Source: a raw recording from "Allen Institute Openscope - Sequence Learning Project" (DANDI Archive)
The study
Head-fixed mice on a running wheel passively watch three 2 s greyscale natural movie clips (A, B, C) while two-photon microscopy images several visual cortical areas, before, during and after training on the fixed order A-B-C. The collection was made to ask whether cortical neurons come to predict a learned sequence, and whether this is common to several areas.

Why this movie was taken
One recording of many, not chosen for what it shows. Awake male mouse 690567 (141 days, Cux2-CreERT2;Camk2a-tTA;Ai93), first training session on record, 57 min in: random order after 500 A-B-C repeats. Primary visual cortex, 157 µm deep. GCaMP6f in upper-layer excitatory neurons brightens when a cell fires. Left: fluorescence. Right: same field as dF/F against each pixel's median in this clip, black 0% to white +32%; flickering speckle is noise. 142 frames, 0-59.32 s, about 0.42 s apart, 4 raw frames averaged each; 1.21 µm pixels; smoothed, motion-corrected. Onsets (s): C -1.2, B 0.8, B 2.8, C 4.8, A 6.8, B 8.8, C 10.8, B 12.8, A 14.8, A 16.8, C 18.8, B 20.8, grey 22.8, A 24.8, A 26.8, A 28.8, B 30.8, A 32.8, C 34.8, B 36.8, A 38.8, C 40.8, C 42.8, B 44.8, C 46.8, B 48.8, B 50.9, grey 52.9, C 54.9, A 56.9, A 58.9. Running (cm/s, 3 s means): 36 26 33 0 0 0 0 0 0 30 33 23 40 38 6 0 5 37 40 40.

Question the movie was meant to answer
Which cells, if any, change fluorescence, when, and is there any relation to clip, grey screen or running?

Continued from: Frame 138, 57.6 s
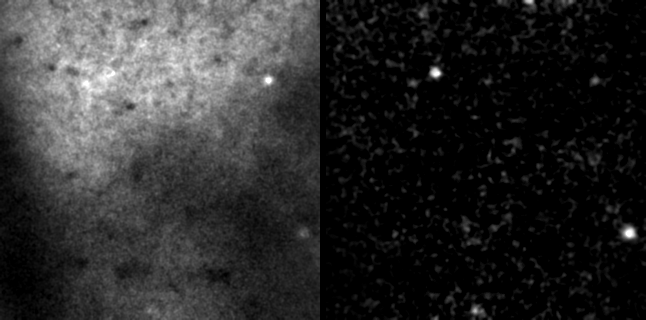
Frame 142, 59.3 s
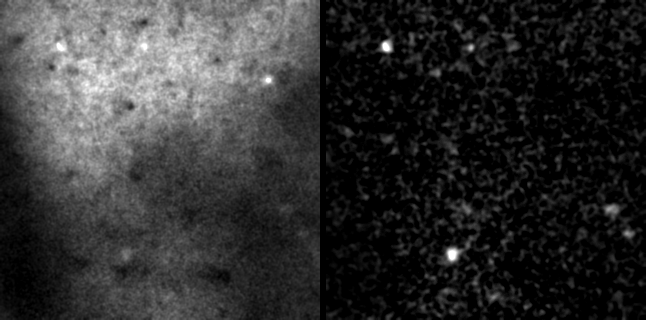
Layer 2/3 hands activity between neurons through late clip A and into its repeat, while the mouse runs fast. The late-A upper-edge neuron is bright at 58.1 and 58.5 s, 1.2–1.6 s into A, the phase at which it fired at 16.0–16.4, 18.1 and 28.2 s and never outside A. In the bright neuropil, a neuron fires at 58.1 s, as it did late in A at 8.0 and 29.9–30.3 s; another cell flares at 58.5 s with branching, dendrite-like processes around it, which favours calcium entry.

A lower neuron rises at 58.5 s, peaks at 58.9 s and fades in place by 59.3 s, as expected for a burst and GCaMP6f decay. It started before the second A and was active at an earlier end of A (30.7–31.1 s). An upper bright-neuropil neuron strengthens by 59.3 s.

The lateral-margin A cell returns, so far weakly, 0.4 s into the repeat. Overall, sparse firing occurs in every clip, in grey, running and still, but it is ordered: many neurons fire at one phase of one clip each time it plays. More cells fire per moment in the later running bouts, while nothing here separates the learned order from the clips themselves.

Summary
Layer 2/3 excitatory neurons combine visual input relayed through layer 4 with local recurrence, inhibition, feedback and running-related modulation. GCaMP6f reports their spiking as calcium entry. Here they fired sparsely, in brief bursts that passed between small sets of cells, but largely in an order set by the clip. A lateral-margin neuron fired 0.4–1.1 s into 7 of 10 As and in no other clip. An upper-edge neuron fired 1.2–1.7 s into A, a bright-neuropil neuron in the last 0.2 s or so of most Cs, and others at 1.4–1.7 s or at the very end of most Bs. Two different corner cells were active: one in both B and C, mainly at rest (9.7–14.3, 22.3, 47.5–49.6 s), the opposite one in C (35.3–36.2, 41.2–42.5 s). In grey, a cell fired at 24.4 s, and its compact neighbour with its dendrites at 53.9–54.7 s. Field-wide signal rose 1.2–1.6 s into B and dipped about 0.8 s into A, without loss of focus that could be detected, so neuropil input probably followed the clips too.

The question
Yes for clips. Individual neurons change fluorescence at repeatable clip phases: the pattern of local activity in one presentation, compared with the others, identifies the clip in 27 of 27 cases, against 10–11 when clip times are deliberately misaligned. This agrees with the sparse, precisely timed episodes of V1 responses to natural movies in other work (PMC8397750). Two later sessions of the same mouse image the same field, and several of these cells fire there at the same phases. Responses are not perfectly reliable, and most A, B and C cells fire after any predecessor. Grey drives a few cells, two grey periods being too few here to prove it. Running is not needed: the A cell fires at rest (25.7 s). Active cells are about three times as many per frame in the later running bouts (27–42, 51–59 s) as at rest (9–27 s), but hardly more in the first bout, so the effect is tentative. Learned prediction is not shown: no cell clearly signals an expected but absent clip, and one session cannot reveal change with training.

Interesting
1. The cells tile the clips. For A, different neurons fire near 0.3, 0.8, 1.3 and 2.0 s, so the population carries time within the clip. High confidence in the clip timing. Extract all traces and test whether the order differs when A-B-C follows its trained order.

2. The field-wide signal rises late in B, to a mean of nearly 3% against 0.3% at that phase of other clips, and dips in A. A mid-B rise and an early-A dip recur in both later sessions. Clip-timed neuropil input, or movement evoked by the clip, could explain this. Moderate to high confidence in the timing, lower in the cause; a small axial shift is not excluded. Add a calcium-independent label, pupil and body video.

3. The compact bright cell lit up with several dendrites in grey, the dendrites fading well before the soma, as expected for a prolonged burst with faster clearance in thin processes. All five of its large onsets in the two later sessions also fell in grey, running or not, though many greys passed without one. Moderate confidence in a grey or clip-offset preference. Test with repeated grey periods; its high baseline could be checked for sensor overexpression.

